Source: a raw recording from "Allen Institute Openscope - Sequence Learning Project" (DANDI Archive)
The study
Head-fixed mice on a running wheel passively watch three 2 s greyscale natural movie clips (A, B, C) during two-photon imaging of four visual cortical areas. Random-order sessions come before and after training sessions, which repeat A-B-C for 50 min, then give 20 min of random order. The study asks whether neurons come to predict a learned sequence, and whether this is shared across areas.

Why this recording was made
It is one of many, not chosen for its content. It is from the random-order end of a training session (68 min in, after 500 A-B-C repeats; no earlier training on record). Awake female 687158, 127 days, Cux2-CreERT2;Camk2a-tTA;Ai93: GCaMP6f in upper-layer excitatory neurons brightens with firing. Area PM, 175 µm deep, single plane. Left: fluorescence. Right: dF/F against each pixel's clip median, 0 to +28%; flickering speckle is noise. 142 frames, 0-59.33 s, about 0.42 s apart (4 raw frames averaged, so brief events are blurred); 1.18 µm pixels; smoothed; authors' motion correction. Onsets every 2 s from A at 0.7 s: A A C grey grey C B C B grey A B C A B A A B A grey C C grey grey C B A B A grey (last 58.8 s); B was on at 0 s. Running speed 0 throughout.

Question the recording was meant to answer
Which cells or processes in PM, if any, change in fluorescence, when, and is there any relation to the clips or grey screen?

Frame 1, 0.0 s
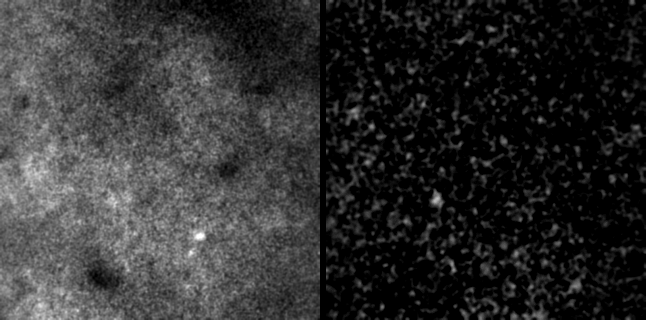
This field holds the upper-layer excitatory network of area PM, a higher visual area fed by primary visual cortex and other inputs. When these neurons fire, calcium enters and GCaMP6f brightens within a fraction of a second. It then dims quickly: in other mouse visual cortex work the half-decay was about 0.14-0.35 s (PMC4177405), so a brief burst can fade almost completely between two of these frames. The random clip order after 500 A-B-C repeats tests whether the cells answer clip content, expected order or neither; one short stretch can only hint at this.

At the start, with clip B on and the mouse still, PM shows little synchronous activity. Most of the signal is a diffuse haze, probably neuropil (dendrites and axons) plus out-of-focus cells, and few cell bodies stand out. The dark, rounded gaps are probably blood vessels crossing the plane or their shadows, and the dim corner may lie under a larger surface vessel. One compact bright body with a smaller neighbour is no brighter than its own median, so its brightness suggests high resting fluorescence, perhaps from an overfilled cell or autofluorescence, rather than firing now.

In dF/F, one compact patch left of the bright body, about the size of a cell body, rises about 15% above its surroundings, 1.3 s into B. It could be an active neuron, but a single frame cannot separate a calcium transient from noise, or tie it to clip B.

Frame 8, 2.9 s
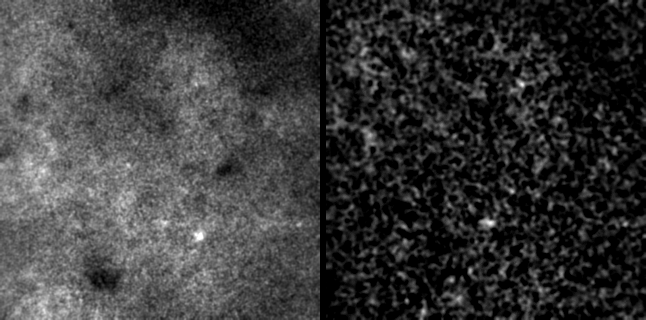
PM fires weakly at the end of B, stays sparse through most of the first clip A, then a few cells fire and a weaker, broader signal follows. At 0.4 s, 1.7 s into B, two faint spots rise at the left, one beside the upper-left vessel shadow and one just below it, each 10-13% above its surroundings. The field then goes nearly quiet around the switch to A. At 2.1 s, about 1.4 s into A, a compact body on the left brightens sharply in both fluorescence and dF/F (about 21%), then fades to a faint trace by 2.5 s. That speed suits a short burst of spikes in one neuron, or a bright process, reported by GCaMP6f; a second, smaller spot at the upper-left edge and a few weaker ones light up with it.

A different spot, left of the steadily bright body, stays raised at 2.5 and 2.9 s, so noise is less likely there. The surrounding haze also rises, by about 2% everywhere at 2.5 s and nearly 4% in the upper left at 2.9 s, least in the dim corner. It probably reflects shared neuropil input, though slight axial brain movement could contribute. Because the rise is already visible at 2.5 s, the second A at 2.7 s probably did not start it. The patch at 0.0 s was gone by 0.4 s and remains unresolved.

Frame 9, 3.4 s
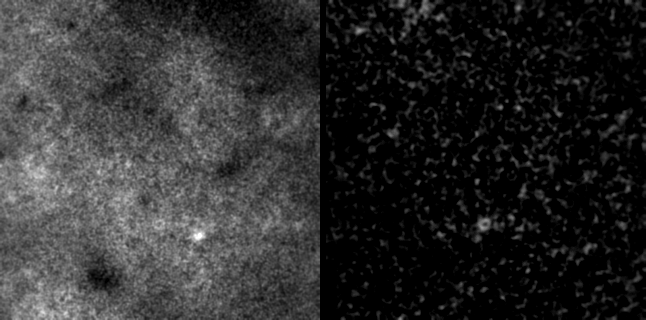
PM drops back toward low activity about 0.7 s into the second clip A, so this clip has not yet evoked a visible population response. The shared haze that rose at 2.5-2.9 s falls across most of the field within one frame, leaving a weak remnant along the upper edge. A brief, synchronous neuropil input that ended could do this, since GCaMP6f can dim substantially in 0.4 s. The field does not shift sideways by even a pixel, and the vessel shadows differ between these frames no more than noise makes them differ elsewhere, so nothing here demonstrates that the brain moved. A small change in depth cannot be ruled out, because there is no calcium-independent marker.

The spot left of the steadily bright body is still raised, but weaker. Its signal now looks like a small ring, which would fit a cell body with indicator excluded from the nucleus, although speckle can form rings too. Its persistence and fading over about a second suit a decaying calcium transient in one neuron, begun before the second A.

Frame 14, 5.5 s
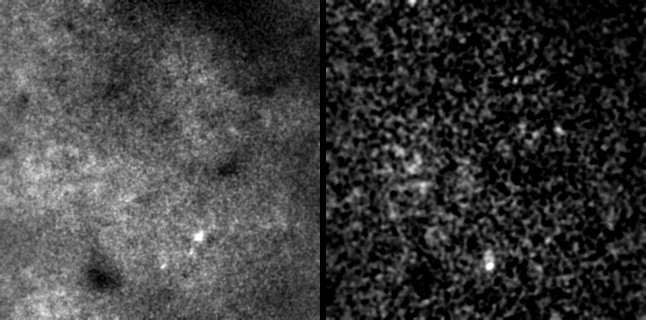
PM fires in single scattered sites through the rest of the second A, then brightens more broadly early in C. The ring-shaped cell is quiet by 3.8 s. A diffuse patch in the lower left, probably a cell body and its surround, rises about 16% then, 1.1 s into A, and is slightly weaker at 4.2 s. At 4.6 s it has gone and a separate small spot about 15 µm away shows instead. The field is otherwise nearly silent at 4.2 s, so the body that fired 1.4 s into the first A shows no clear repeat.

Around the A-to-C switch, a mid-field spot flashes in one frame (4.6 s), and the steadily bright body rises by about 12% at 4.6 and 5.0 s, so it may be partly activity-dependent. A spot below and left of it grows over three frames, from nothing at 4.6 s through about 11% at 5.0 s to 23% at 5.5 s. A build-up like that suits a neuron or process firing more strongly.

At 5.5 s, 0.8 s into C, the haze also rises, most on the left. C may be driving neuropil; slight axial movement remains possible, but no structure clearly shows it.

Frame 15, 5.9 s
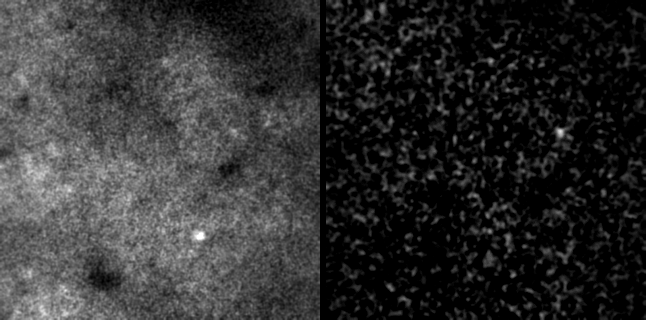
About 1.2 s into C, PM falls back to near-baseline, so the broad rise at 5.5 s was not a sustained response to the clip. The haze drops across most of the field within one frame, leaving only a weak remnant in the upper left. The spot below and left of the steadily bright body falls from about 23% to 7% over its surroundings. Having built up over the two preceding frames, it rises and falls as a short calcium transient would; a half-decay near 0.25 s is ordinary for GCaMP6f. The bright body's smaller neighbour dims too. It had been slightly raised at 5.5 s, so it may have shared that activity, or a small change in depth may have favoured it briefly.

One compact site above the mid-field vessel shadow behaves differently: it stays raised from 5.5 to 5.9 s while its surroundings dim. It is a good candidate for sustained local activity, perhaps in a small cell body or process. One presentation cannot tie it to C.

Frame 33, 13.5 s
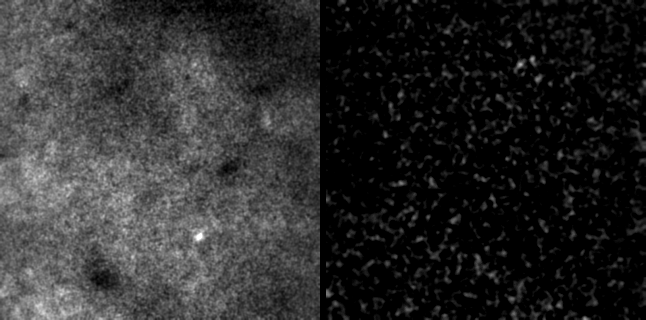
PM stays sparse, but individual neurons now fire strongly in grey as well as during clips, so visible activity does not require a movie. At 7.2 s, 0.5 s after grey replaced C, two compact bodies, one beside the mid-field vessel shadow and one near the right margin, rise 32-42% while the haze drops to its lowest level so far, as neuropil would if visual drive had gone. The vessel-side cell fades to a weak trace. The right-hand cell dims, rebrightens at 8.4 s and peaks at 53% at 9.3 s, 0.5 s into the second grey, as another body flashes left of the steadily bright one. Repeated rebrightening needs repeated firing, not slow calcium clearance. The cell is silent by 10.9 s, just after C returns. Ongoing activity or a response to C ending could explain this.

From 11.4 s, in C, a different set takes over. A body at the lower-left edge is bright at 11.4 s and again at 12.2-12.6 s, and a mid-field body is intense at 11.8 and 12.2 s, 1.0-1.4 s into C, with a weaker neighbour below it and patches to its left. A body on the right follows at 12.6 s. None stood out 1.2 s into the first C, so these may or may not be C responses. By 13.5 s, 0.8 s into B, PM is nearly quiet.

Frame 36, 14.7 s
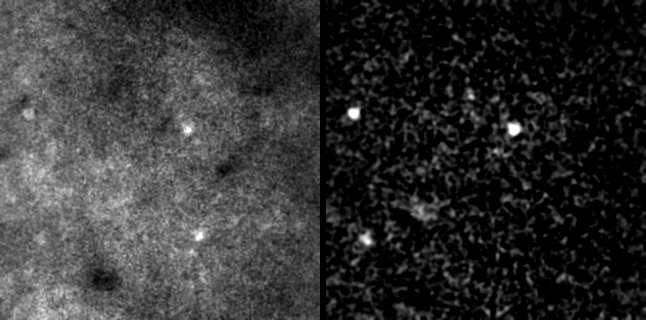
PM moves from near silence into a short run of sparse firing late in B, with different neurons active in succession rather than the population firing together. A body beside the upper-left vessel shadow is faint at 13.9 s, very bright at 14.3 s (about 48%) and dimmer by 14.7 s. That rise and fall suits a spike burst followed by calcium clearance. A second compact site, lower and nearer the middle, flashes at 14.3 s. By 14.7 s only a broader, weaker patch beside it remains, perhaps dendrites or an out-of-focus cell. Both sites coincide, within about 2 µm, with spots that rose faintly at 0.0-0.4 s, at the same stage of the previous B. The same two neurons may therefore be answering the late part of B, a first hint of a clip-related response.

At 14.7 s a mid-field body and a lower-left one newly brighten while the haze is falling, so local firing is likelier than movement. The mid-field body lies about 13 µm from the one that fired in the previous C and is probably a different cell. C is only just starting, so late B input or ongoing activity probably contributes, though frame averaging could include an early C response.

The haze peaks at 14.3 s, about 1.6 s into B, so shared input or movement remains possible for the weaker patches near the steadily bright body. Two B presentations, one only partly seen, cannot establish tuning.

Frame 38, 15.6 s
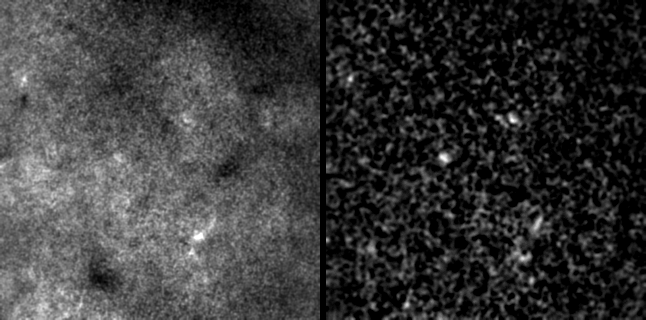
PM falls almost silent just after C begins, then a few separate sites brighten about 0.9 s into the clip, without a strong population response. At 15.1 s the upper-left body keeps only a faint trace, consistent with calcium clearing after its burst at 14.3 s. The lower-left body leaves only a weak, diffuse patch, and the strong mid-field body has gone within one frame. A brief GCaMP6f transient can end that fast, so the loss does not argue against firing.

At 15.6 s a compact site left of centre brightens in dF/F. A partly ring-like one also appears just above the vanished mid-field body. It sits at the same place as the mid-field body that fired 1.0-1.4 s into the previous C, so the same neuron is probably becoming active again in this one. The haze rises as well, and a thin process beside the steadily bright body and its small neighbour brighten with it. The process could be a dendrite filling with calcium; a slight change in depth could also bring both into view, but the vessel shadows and field position give no independent sign of it.

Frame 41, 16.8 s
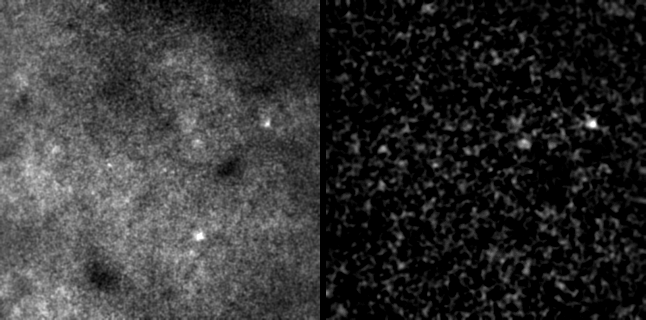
Late in C, PM produces its clearest local calcium transient of this stretch, in one mid-field neuron. The partly ring-like site seen at 15.6 s becomes intense at 16.0 s (about 43%), halves by 16.4 s and has nearly gone by 16.8 s. That rise and graded fall suits a spike burst followed by calcium clearance. It is the same body that fired in the previous C, and both times it was active 0.8-1.6 s after onset, so a response to this part of C is now a serious candidate; it did not fire in the first C. A compact neighbour just below peaks one frame later, as it did weakly in the previous C. It lies about 15 µm from the body that vanished after 14.7 s and is probably a different cell. The body at the lower-left edge that fired in the previous C also brightens again at 16.4 s.

The left-of-centre site and the thin process beside the steadily bright body are gone by 16.0 s, so they were brief, whether from single bursts or from a small change in depth. Patches near the left edge and below centre at 16.4 s are equally brief.

A compact body on the right is strong at 16.8 s, only 0.1 s into B. It was already faintly visible at 16.4 s, so B probably did not start it; a body at the same place was bright at the end of the previous C.

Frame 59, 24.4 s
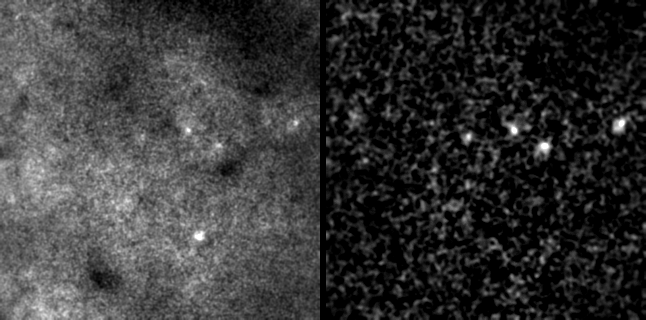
PM keeps alternating between near silence and brief firing in small groups of neurons, and some of these groups now repeat. Late in B, at 18.5 s, the body beside the upper-left vessel shadow brightens about 24%, 1.7 s into the clip. It was also active late in the two previous Bs, so it is a candidate for B-locked firing. The site nearer the middle that joined it before rises weakly at 18.1 s. The steadily bright body's neighbour brightens then too, as it did about 1.1 s into the previous B, so that may be activity rather than movement.

At 19.4 s, 0.7 s into grey, a right-hand body at or beside the one bright at 16.8 s becomes intense (about 39%). The left-side body from 2.1 s joins it and peaks a frame later; both are gone by 20.6 s. Early grey also held strong firing at 7.2 s, but in other cells.

A is not silent. A lower-left body and a spot at the upper edge rise at 21.0 s, 0.3 s into A. A body right of the steadily bright one flashes at 22.3 s, and a mid-field one reaches about 31% at 22.7 s. Early in B, at 23.6 s, a lower-right site rises weakly.

At 24.4 s, 1.7 s into B, four compact sites brighten while the steadily bright body barely changes, favouring firing over movement. One is the mid-field body from 14.7 s, also late in B. The others lie 45 µm or more from the grey-active pair of 7.2 s and are different cells. The upper-left body is silent this time.

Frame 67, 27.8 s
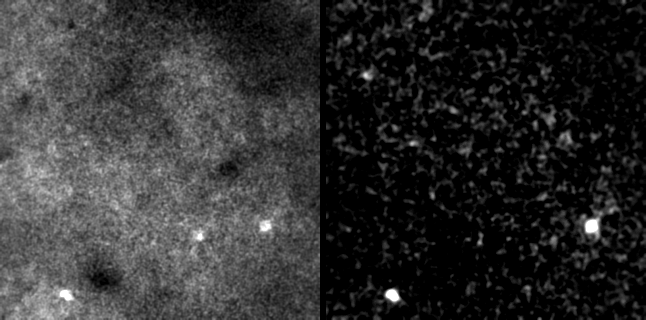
PM falls silent through early C, then two neurons fire strongly about 1.1 s into A. Of the four sites bright late in B, only the left member of the central pair is still strong at 24.8 s; all are quiet or nearly so by 25.7 s, as calcium clearance would produce. At 26.1 s, 1.4 s into C, the haze rises with one weak patch in the lower field. The mid-field body that fired late in the two previous Cs stays silent. A response to C in that cell would therefore have to be unreliable, active in two of four presentations so far.

At 27.4 s, 0.7 s into A, a body above the vessel shadow flashes (about 29%), and is a faint patch by 27.8 s. Then a body right of the steadily bright one and another at lower left each rise about 32% while the surrounding haze is low, favouring spike bursts over movement. The lower-left body sits where one rose at 21.0 s, early in the previous A, so it has now been active in two successive As, though at different delays. The patch that fired 1.1 s into an A at 3.8 s lay 20 µm or more away and was probably another cell. The right-hand body has not been active before.

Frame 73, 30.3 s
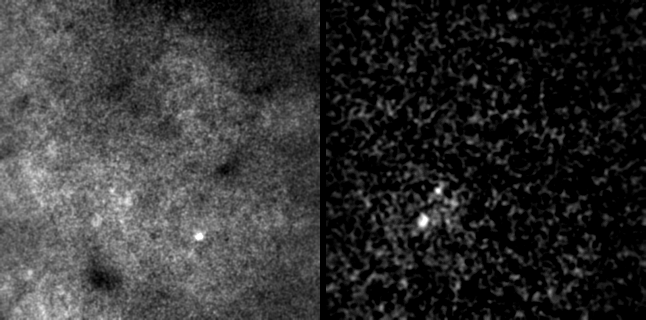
PM's two strong transients in A end before B begins, and other sites then take over. The body right of the steadily bright one stays intense at 28.2 s as a short strand beside it brightens, perhaps its dendrite, then fades to about 14% by 28.6 s. The lower-left body, still about 28% at 28.2 s, falls to 9% one frame later. Both declines are ordinary for GCaMP6f after firing stops. A separate site just below the lower-left body and a weaker one alongside appear as it fades, so neighbouring cells or processes fire in succession; the right-hand body's smooth fall argues against the plane jumping at that moment.

The lower site lasts until 29.0 s, so B did not start it. B then finds PM nearly silent except for one lower-right site, which rises about 20% at 29.5 s, 0.8 s into the clip, and fades. The same place rose weakly at the same stage of the previous B, at 23.6 s, so this is a candidate for an early-B response.

At 30.3 s, 1.6 s into B, a partly ring-like body left of the steadily bright one brightens with a small companion and a patch of local haze, probably a neuron and surrounding neuropil. The upper-left body that fired late in three earlier Bs is silent for a second time, so late-B firing in that cell is not reliable.

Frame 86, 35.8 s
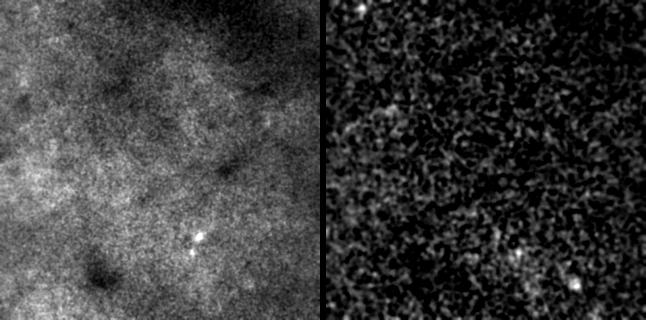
PM falls nearly silent through two consecutive A clips, then a lower-right neuron fires early in B and the field brightens weakly and broadly. The ring-like body active late in B is gone by 31.1 s, 0.4 s into A, when a compact upper-left site is intense and a weaker one shows below it. A spot at the upper edge rises too, at the same place and stage as at 21.0 s in an earlier A. The low haze favours local firing there, but the two left sites have gone by 32.0 s.

The lower-left body, candidate for A-related firing, stays quiet at 32.0 s and is at most faintly raised at 34.1 s, 1.3 and 1.4 s into the two A clips. Its partner right of the steadily bright body is silent too. Neither answers every A.

At 35.3 s, 0.6 s into B, the lower-right site rises about 24% and is still raised at 35.8 s. It is the same place that rose at 23.6 and 29.5 s, each time 0.5-1.0 s into B, and this time before the haze peaks, so it is probably one neuron answering the early part of B. By 35.8 s haze has risen about 3% across much of the field and an upper-left spot joins. The steadily bright body's neighbour reappears with them, as it did about 1.1-1.4 s into two earlier Bs; recurring activity or slight axial movement could explain it.

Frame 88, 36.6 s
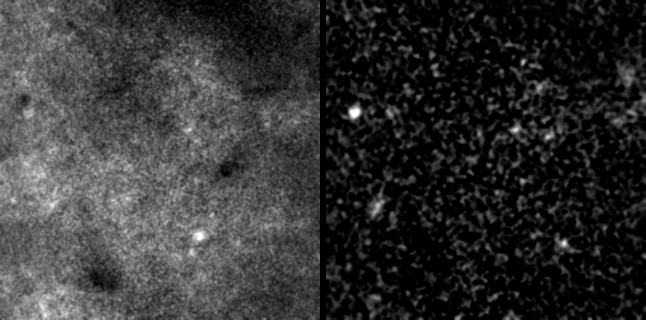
Late in B, PM produces strong local calcium transients in a few separate neurons, and some have fired at this point before. At 36.2 s, 1.5 s into B, a body beside the small left vessel shadow, a tapered body below it and a weaker one to its right all brighten by 23-31%. By 36.6 s the first remains raised, the tapered one is a faint oblique streak, and the third is gone. The tapered outline may be a pyramidal cell body with a proximal dendrite. The staggered fading suits bursts of differing size or duration, and the losses need no movement, since GCaMP6f can clear a short burst within a frame.

The lower-right site falls steadily from 35.3 s and has gone by 36.2 s, as a calcium transient in one neuron would.

Since A starts only at 36.7 s, it did not trigger these transients. The vessel-side body lies at the same place as the one active 1.5-1.7 s into B at 14.3 and 18.5 s, and faintly at 0.4 s. The body to the right matches the site that joined it at 14.3 s. The mid-field body seen late in B at 14.7 and 24.4 s also rises weakly at 36.6 s. B therefore probably raises the firing of these neurons near its end, although the vessel-side body missed the Bs at 22.8 and 28.8 s.

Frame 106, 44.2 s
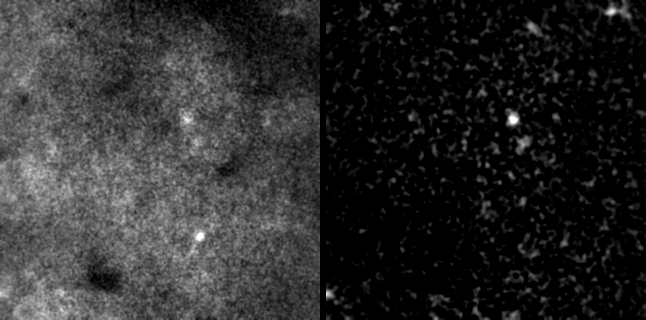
PM alternates between near silence and small active groups, several of which repeat earlier clip-related activity. At 37.0 s, 0.3 s into A, a left body rises about 22% and the upper-edge spot about 17%. Both places were also active 0.3 s into A at 31.1 s, so they are candidates for an early-A response. At 37.9 s, 1.2 s into A, a site beside the steadily bright body, a thin oblique process to that body's right and the lower-left body brighten. The lower-left body is the one that fired 1.1 s into A at 27.8 s. The thin process lies about 30 µm from its right-hand partner, so it is probably a separate dendrite, and the partner itself is silent.

PM is nearly silent in the sampled grey, with low haze. At 41.2 s, 0.4 s into C, two left bodies flash, one reaching about 38%. Its companion also fired in A at 2.1 s and in grey at 19.8 s, so that cell is not clip-selective. The mid-field body that fired in the Cs at 11.8 and 16.0 s is weakly raised at 41.7-42.1 s, 0.9-1.3 s into C, absent at 42.9 s, then bright (about 27%) at 44.2 s, 1.5 s into the second C. A weaker neighbour lies just below, as at 16.4 s. It has now been active in four of six Cs and, at this sensitivity, never outside C, so C very probably drives this neuron, though not on every presentation.

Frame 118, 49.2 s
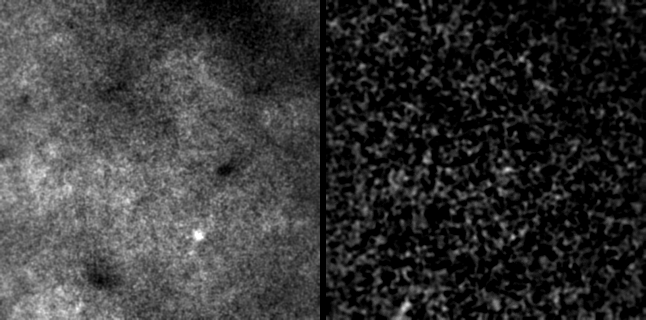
PM falls almost silent across the switch from C to grey, fires once locally in grey, and then its diffuse signal recovers. The mid-field body that was bright late in C, and its neighbour, leave no trace by 45.0 s, 0.3 s into grey. GCaMP6f could clear a brief burst that fast. The first grey stays quiet, so the strong early-grey firing at 7.2 and 19.4 s is not a reliable response to clip offset.

Haze is low through the first grey, as it was in much of the earlier grey, which fits neuropil losing visual drive. It recovers first in the lower field by 47.5 s, eases in that region by 48.4 s, then spreads weakly across much of the field by 49.2 s, 0.5 s into C. Because it began in grey, C cannot be its only cause; ongoing neuropil input or slow axial drift could explain it.

At 47.1 s, 0.4 s into the second grey, a small site above the mid-field vessel shadow brightens by about 38%. It halves by 47.5 s and is gone by 48.0 s, a normal calcium transient in a small cell body or process. A spot just left of the steadily bright body flashes at 48.8 s, as C begins, and at 49.2 s a weak oblique streak at the lower edge may be a dendrite. No clear cell-body response to C is visible yet.

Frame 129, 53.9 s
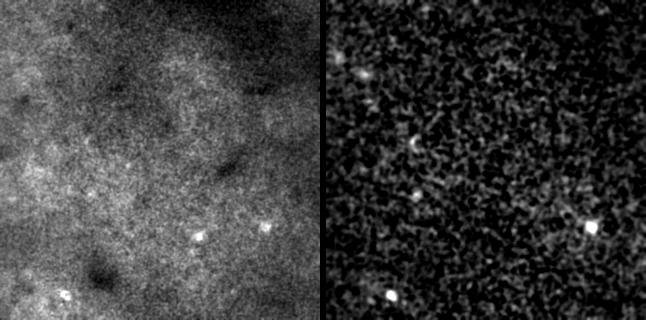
PM stays quiet through C and most of B, then about 1.2 s into A two neurons fire strongly. At 49.7 s, 0.9 s into C, the mid-field body active in earlier Cs rises weakly (about 12%) and a left-of-centre site flashes, so C still finds that neuron, but only just. At 51.3-51.8 s, 0.5-1.0 s into B, the lower-right site rises weakly, for the fourth B in a row. PM is silent at 52.2 s, so the late-B bodies miss this presentation.

A then replays much of the pattern seen from 27.4 s. An upper-left body fires at 53.0 s, 0.3 s into A, where one fired 0.4 s into A at 31.1 s. The body above the mid-field vessel shadow flashes at 53.4 s, 0.7 s into A, as at 27.4 s. At 53.9 s a compact body right of the steadily bright one and another at lower left rise about 21-23%. They occupy the same places, within about 2 µm, as the pair active 1.1 s into A at 27.8 s. The same cells firing in the same order at the same delays is strong evidence that A drives them, though not on every presentation: the right-hand body was silent in six of the eight As shown so far.

Weaker sites appear as well at 53.9 s as the haze rises, including a crescent that could be one side of a cell body. The upper-left body is still faintly raised.

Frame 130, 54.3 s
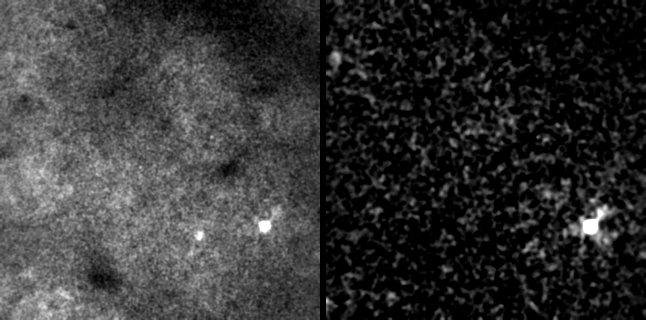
Late in A, one PM neuron becomes the dominant active cell while its partner fades. The body right of the steadily bright one rises from about 23% to 40% and broadens from 53.9 to 54.3 s (1.6 s into A), so it probably kept firing. A short process running up and outward from it lights up with a weak surrounding halo. This is most simply its proximal dendrite filling with calcium, perhaps with out-of-focus light from its other dendrites, though a small neighbouring cell is possible. The steadily bright body barely changes, so a focus shift alone is unlikely to explain so large and local a rise.

A strand also appeared one frame after the body brightened at 28.2 s. With the body at the same place both times, the same neuron has almost certainly fired again late in A.

The lower-left body falls to about 9%, and the crescent and upper-left body are no longer distinct. This is the pace of ordinary GCaMP6f decay after brief bursts. The pair therefore shares an onset, but only the right-hand neuron sustains its firing.

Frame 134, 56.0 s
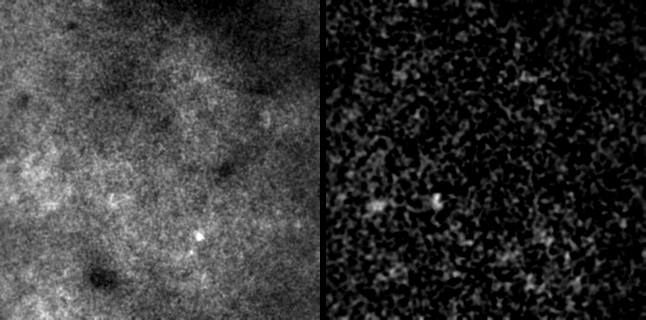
PM's dominant cell stops firing strongly as A gives way to B, and activity shifts to other, briefer sites. The body right of the steadily bright one is already dimmer at 54.7 s, with its process nearly gone, and only a faint trace remains at 55.1 s. This graded loss fits calcium clearance after a spike burst, so B did not end it.

At 55.1 s, 0.4 s into B, a separate body farther right becomes bright (about 25%), then is weak one frame later. The steadily bright body stays in place, so this is not the first cell displaced sideways; a short burst in a second neuron or process is likelier. At 55.5 s, 0.8 s into B, the lower-right site rises weakly, now in five successive Bs at nearly the same delay, so B's early part very probably drives this neuron.

By 56.0 s, 1.3 s into B, two modest sites appear to the left as haze recovers. They lie where two of the three late-B bodies fired at 36.2 s, so they probably mark the start of another late-B response. The bright body's neighbour brightens with them, as it has at this stage of several Bs; activity there is as likely as a slight axial shift.

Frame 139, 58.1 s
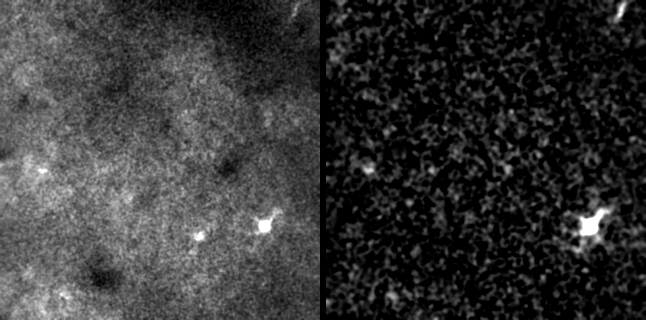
PM fires a small left-sided group late in B, then one neuron strongly late in A. At 56.4 s, 1.6 s into B, the two modest left sites become intense and a third appears beside the small left vessel shadow. All three lie within about 3 µm of the trio active at 36.2 s, 1.5 s into B, and two of them also fired together at 14.3 s. The same small group has thus recurred at the same stage of B, despite silence in other Bs, so B very probably drives it unreliably. By 56.8 s only weak traces remain, a normal fall for GCaMP6f after short bursts.

The upper-edge spot rises again at 57.2 s, 0.4 s into A. The body right of the steadily bright one is faint at 57.6 s, then reaches about 40% at 58.1 s, 1.4 s into A. A process extends up and outward and weaker branches lie below, suggesting a strong spike burst filling a neuron and its proximal dendrites. Body and process occupy the same places as at 54.3 s, so one cell has fired in consecutive A presentations, and in three As overall, only in A. Its lower-left partner is faintly raised (about 10%), so the pair's response is uneven. A thin process in the dim corner also brightens, probably a separate dendrite. Because grey has not begun, clip offset cannot be the trigger.

